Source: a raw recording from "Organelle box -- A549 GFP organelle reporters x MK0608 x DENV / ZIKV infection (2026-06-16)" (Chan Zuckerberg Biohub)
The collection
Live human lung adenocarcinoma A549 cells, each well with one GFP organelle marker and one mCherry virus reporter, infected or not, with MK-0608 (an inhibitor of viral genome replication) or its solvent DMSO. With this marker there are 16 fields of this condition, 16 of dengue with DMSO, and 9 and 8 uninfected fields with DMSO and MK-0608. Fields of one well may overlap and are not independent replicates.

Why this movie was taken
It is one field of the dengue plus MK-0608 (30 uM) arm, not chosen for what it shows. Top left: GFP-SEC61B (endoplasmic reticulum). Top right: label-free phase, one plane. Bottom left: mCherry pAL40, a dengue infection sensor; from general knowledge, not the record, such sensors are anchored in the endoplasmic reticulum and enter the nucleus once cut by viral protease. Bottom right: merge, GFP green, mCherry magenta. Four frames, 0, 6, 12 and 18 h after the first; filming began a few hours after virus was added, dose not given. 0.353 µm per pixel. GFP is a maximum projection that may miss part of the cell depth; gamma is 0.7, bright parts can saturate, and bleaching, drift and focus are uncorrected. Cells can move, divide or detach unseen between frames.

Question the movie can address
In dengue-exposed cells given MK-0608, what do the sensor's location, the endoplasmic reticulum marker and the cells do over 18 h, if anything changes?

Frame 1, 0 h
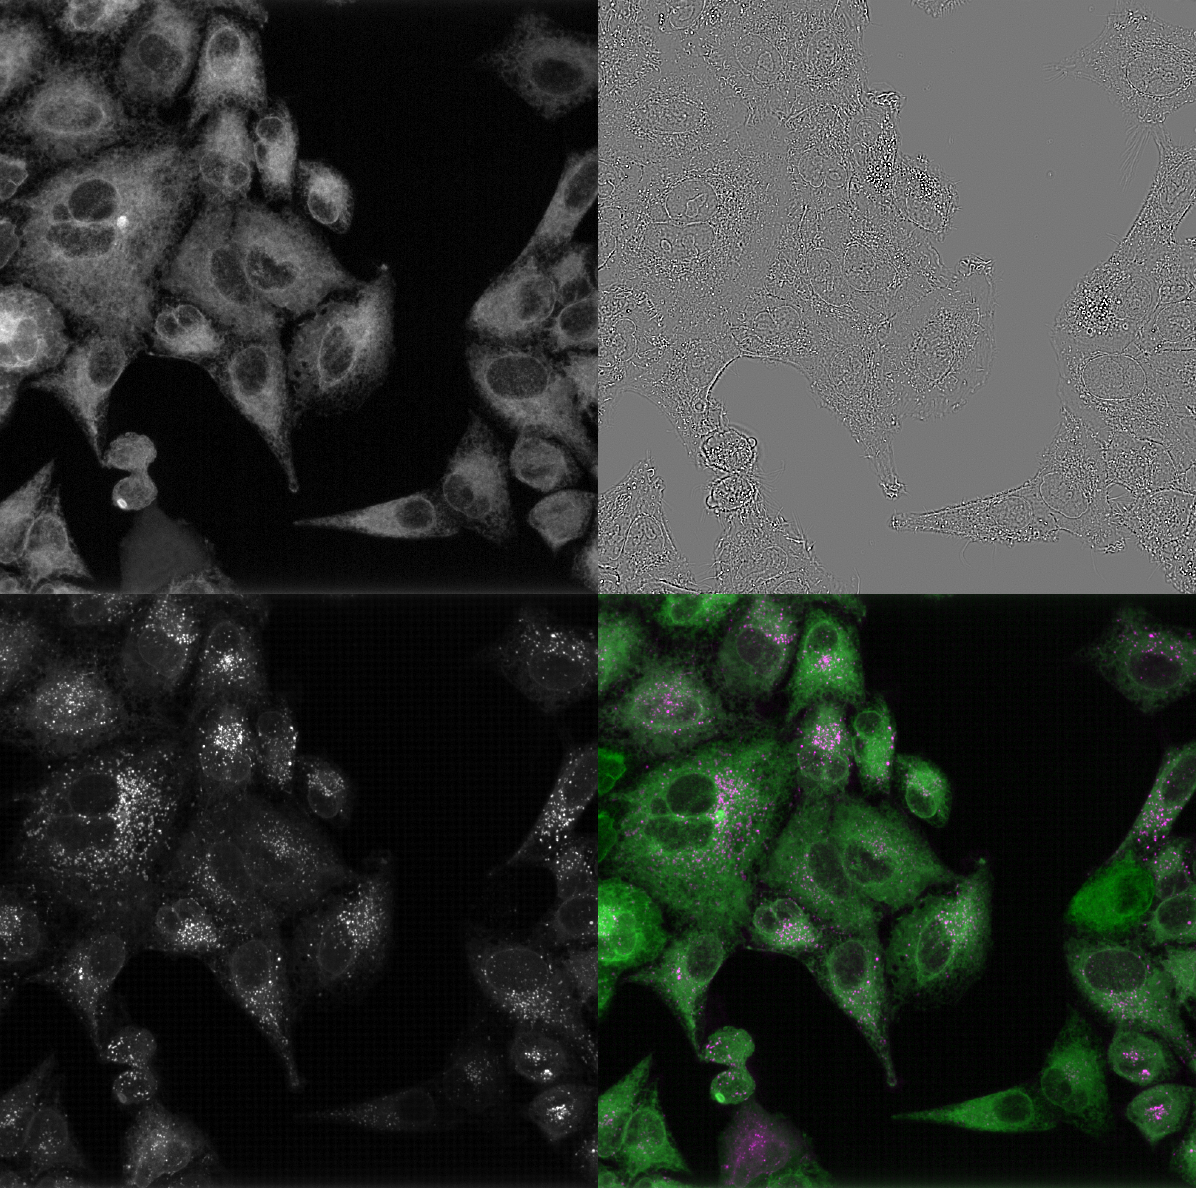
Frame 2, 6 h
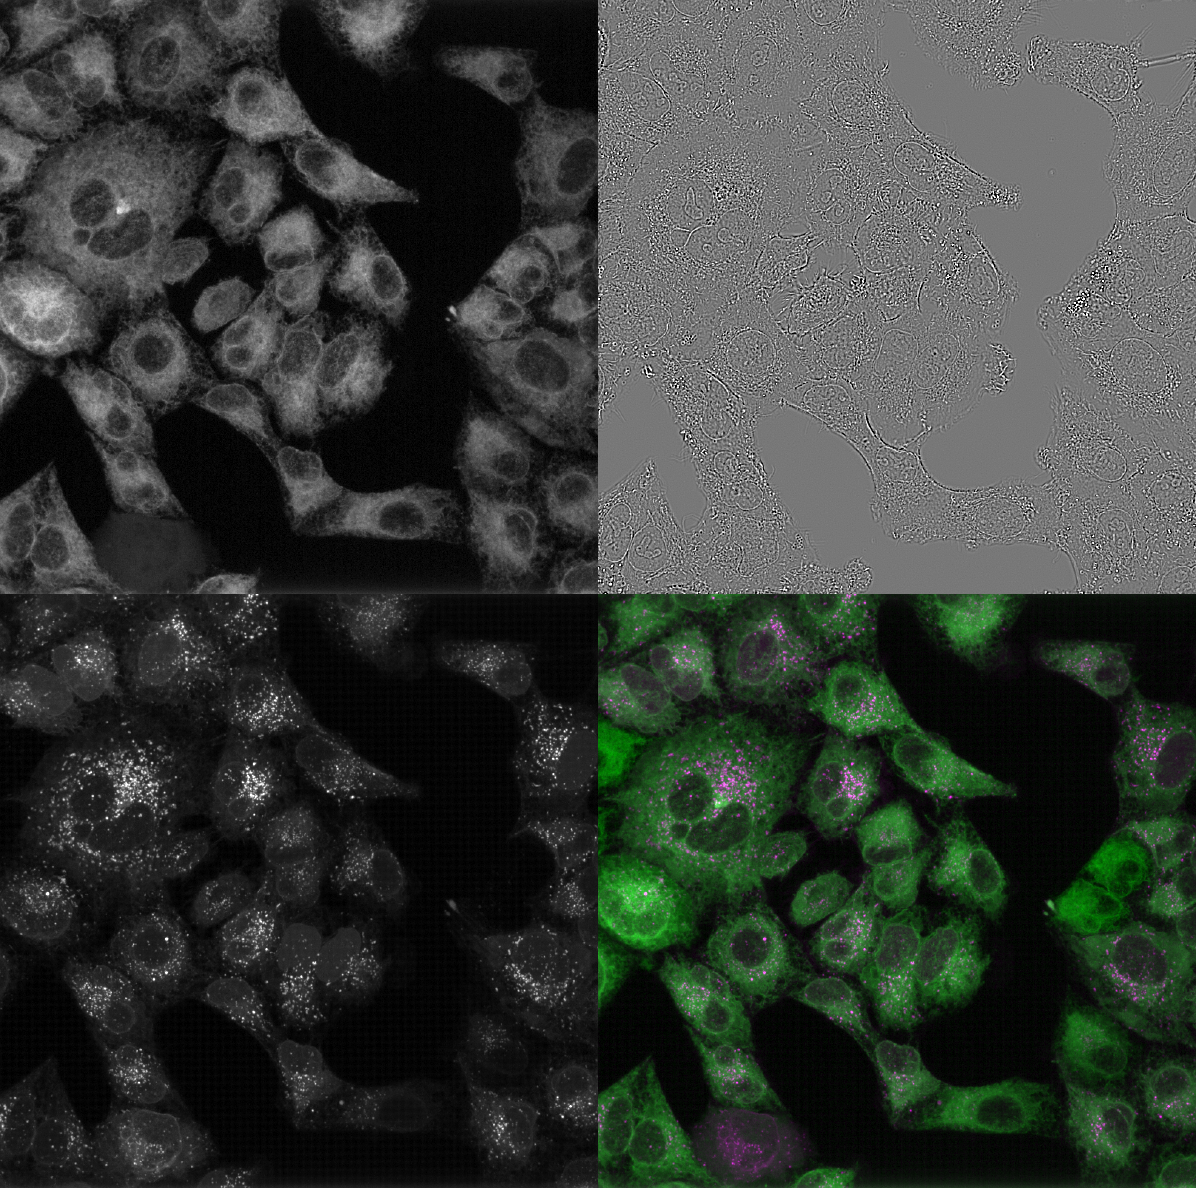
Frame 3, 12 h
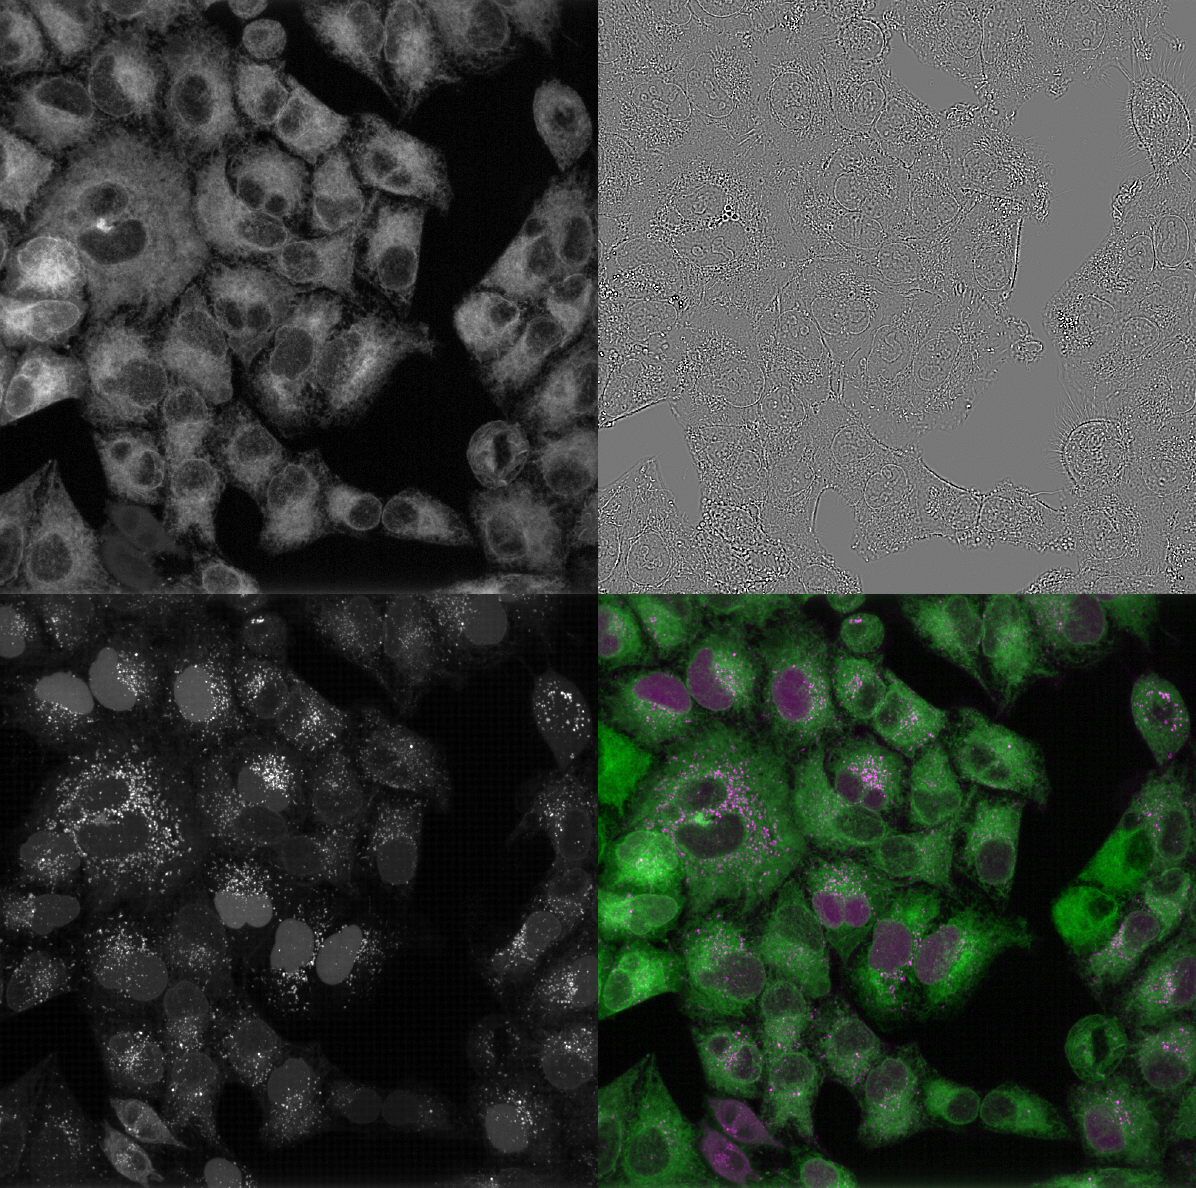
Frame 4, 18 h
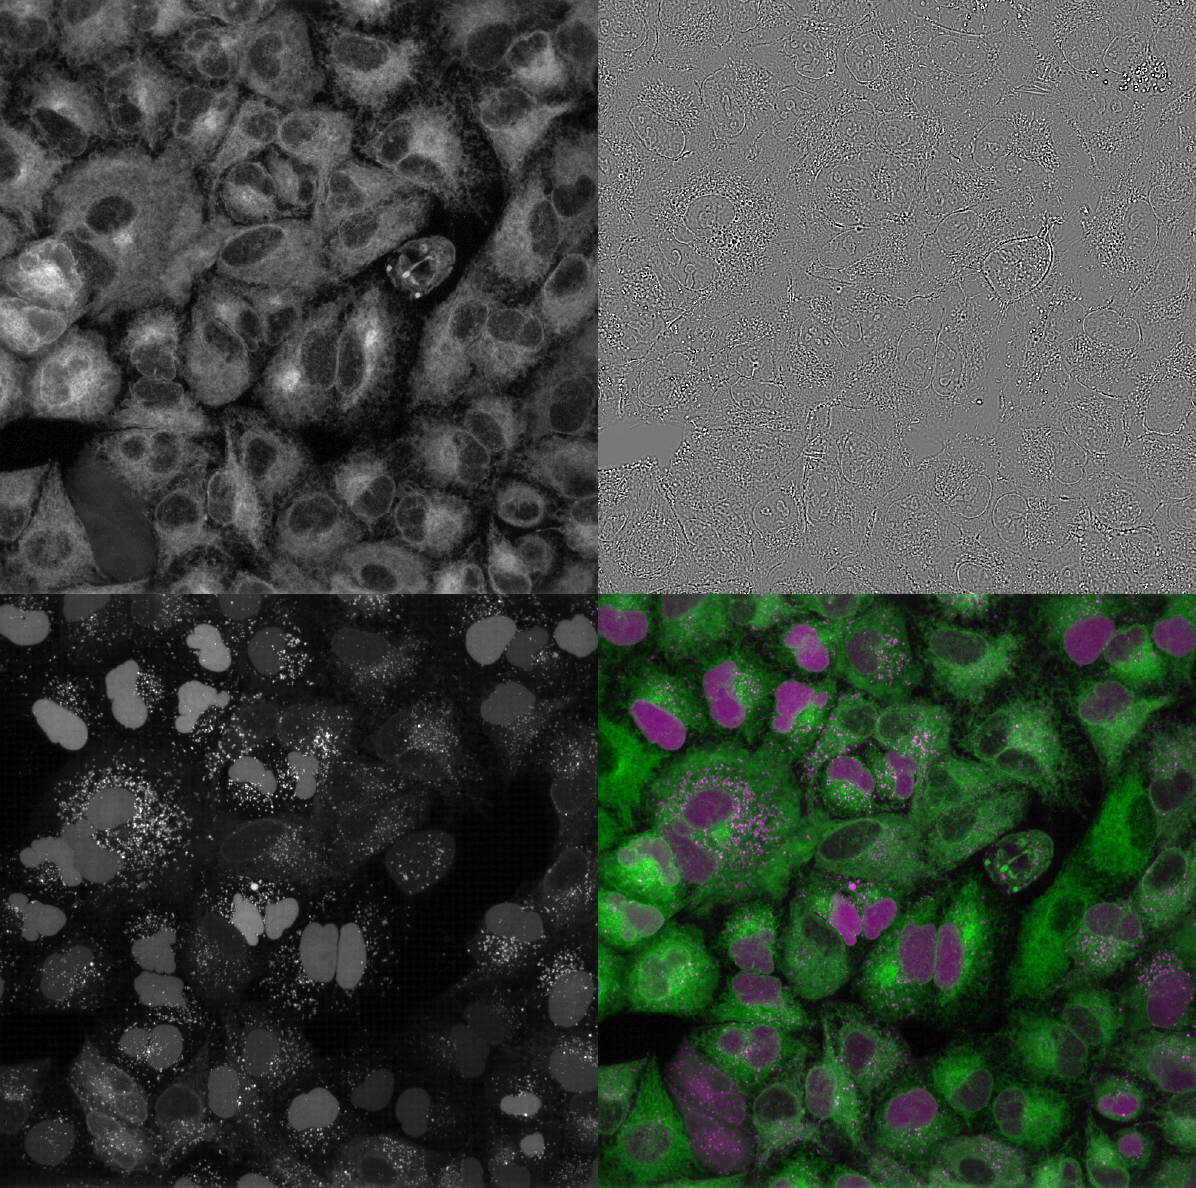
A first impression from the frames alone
Sensor continues to enter new nuclei, and builds up in old ones, despite MK-0608. Seen: filled nuclei rise from about a quarter at 12 h to about half at 18 h, with already positive nuclei brightening. Established: a nucleoside analogue blocks RNA synthesis, not translation of incoming genomes. Inference: steady growth in both the number and the intensity could come from slow product accumulation at constant low protease, or from leaky replication. The two predict different curves: constant protease gives filling that slows as substrate runs out, while replication gives acceleration within a cell. Two time points cannot decide.

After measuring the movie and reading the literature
Dengue protease sensor still fires, later, despite MK-0608
In three fields of one dengue-exposed well given a drug meant to stop the virus copying itself, the infection sensor still moved into most of the counted nuclei by 18 hours, several hours later than in one field without the drug; why it still moves was not tested.

No measurement here tests the cause: the movies hold no viral RNA, no protease inhibitor and no uncuttable sensor, and there is one well per arm. What can be shown is where the sensor goes.

In dengue-exposed cells given MK-0608, mCherry leaves the endoplasmic reticulum and fills nuclei progressively. In the main field nuclei over a bright cut go from 1 of 32 at 6 h to 9 of 40 at 12 h and 27 of 56 at 18 h. The five positive nuclei matched between 12 and 18 h all brightened: the central pair from about 148 to 205, three upper-edge nuclei from about 190 to 330. The scored nuclear regions are not saturated. The reader's observation holds, though the pair was already faintly raised at 6 h.

Uninfected fields set the error. At 18 h, 5 of 34 and 4 of 29 nuclei pass the same cut, with or without drug; most are uneven, as puncta or bright ER projected over a nucleus would look. That makes the 12 h count soft and the 18 h count secure. Flat filled area, less prone to puncta, rises 0.7, 3.5, 6.6% of cell area from 6 to 18 h in the main field and stays at 0.5% or less in both uninfected fields. Two further fields of the same drug well agree: 29 of 44 and 42 of 56 at 18 h.

In one vehicle field 39 of 52 nuclei pass at 12 h and 50 of 55 at 18 h. The drug fields are therefore behind by several hours, not protected. A dose or well difference could produce that delay.

The reader offered constant low protease or leaky replication. Constant protease should fill fastest at first. The only cell followed through all four frames gains 13, 24, then 116 units, which speaks against it; the central pair slows, about 76 then 57, which does not. The proposed curve test is also weaker than stated: a finite sensor pool slows filling under replication too, and protease accumulating from unreplicated genomes accelerates.

Incomplete inhibition remains the plainest account, about 60%, because published EC50 values for dengue and relatives are 5-15 uM (PMC4862633). Against it, that paper reports near-complete loss of Zika antigen at 11 uM. Translation of incoming genomes alone stays at 20-25%.

Sensor filling in untreated dengue infection is published, with onset near 8 h, half-maximum near 14 h and none in mock cells (PMC9640912). What is left as new is the delayed filling under MK-0608 in one well: real, useful for reading this dataset, and ordinary in kind.

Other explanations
1. Protease made only from incoming genomes, without replication (about 20-25%). For: a polymerase inhibitor spares first-round translation (established), and an enzyme sensor amplifies a little protease; protease accumulating from stable genomes would give roughly time-squared filling. Against: many nuclei reach DMSO-like brightness (90th percentile 310, 245, 245 against 290) and little happens by 6 h. Brightness is limited by the sensor pool, so this is weak evidence.
2. Drug added late, slowly activated or unevenly taken up: one route to the leading explanation, not separable here.
3. Constant low protease (about 10%). The pair fits it; the multinucleate cell does not.
4. Spread to new cells (under 10% as main cause). May add late cells; does not explain brightening in the same cells.
5. Drug toxicity, leaky nuclear envelope or time in culture without virus (under 3%). The uninfected MK-0608 field shows no filling trend.
6. Projection, display, focus or saturation (under 3% for the trend). Projection stacks puncta and ER over nuclei, and does create false positives (9/63 in uninfected fields); it cannot by itself give flat, sharply bounded nuclei that appear only in dengue fields. Only four frames and fixed contrast; flat nuclei unsaturated, main-field GFP median steady 208-219.
7. Delay versus DMSO due to well, density or virus-dose difference (about 20-25% for the delay only).

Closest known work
Nearest: PMC9640912 (opened in passages), FlavER, an ER-anchored NLS reporter released by flavivirus protease. In dengue-infected U2OS cells nuclear signal starts about 8 h after infection, half-maximum about 14 h, linear rise on average, none in mock; the text says Fig. 7 plots it. Same: sensor principle, continued rise, absence in mock. Differs: no replication inhibitor seen in the passages read, other cell line, 20-minute sampling. Left as new: only the delayed filling under MK-0608, cell by cell, in one well.
PMC4862633 (opened in passages): 7DMA, which is MK-0608 (established knowledge), against Zika; quotes 5-15 uM EC50 for dengue and relatives; 11 uM almost completely blocked Zika antigen; addition can wait to about 10 h. Same: compound. Differs: Zika, bulk and fixed-cell assays, no protease sensor.
PMC5697845 (not opened, abstract): dengue NS3 protease-driven nuclear biosensor; related tool. PMC7229856 (not opened, abstract): NS5 controls translation of viral RNA; background.
No paper found that follows a protease sensor in single cells under MK-0608; the search was limited to 10 queries over open-access titles and abstracts.

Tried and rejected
An opening-based threshold picked up puncta: uninfected fields scored about 4-7% of cell area at its middle cut; replaced by a flatness measure. Hand-marked nuclei with the same thresholds in controls showed about 10-15% false positives, which led me to lower confidence in the 12 h count. One run returned nothing. Cross-correlation of drug fields 0.14-0.21, not calibrated against a known overlap. No kinetic model was fitted: four points and a finite sensor pool do not separate the models. Searches for MK-0608 in A549 with dengue and translation without replication gave no direct precedent. The tests that would decide cause (protease inhibitor, uncuttable sensor, viral RNA, replication-dead genome) cannot be run on these movies.

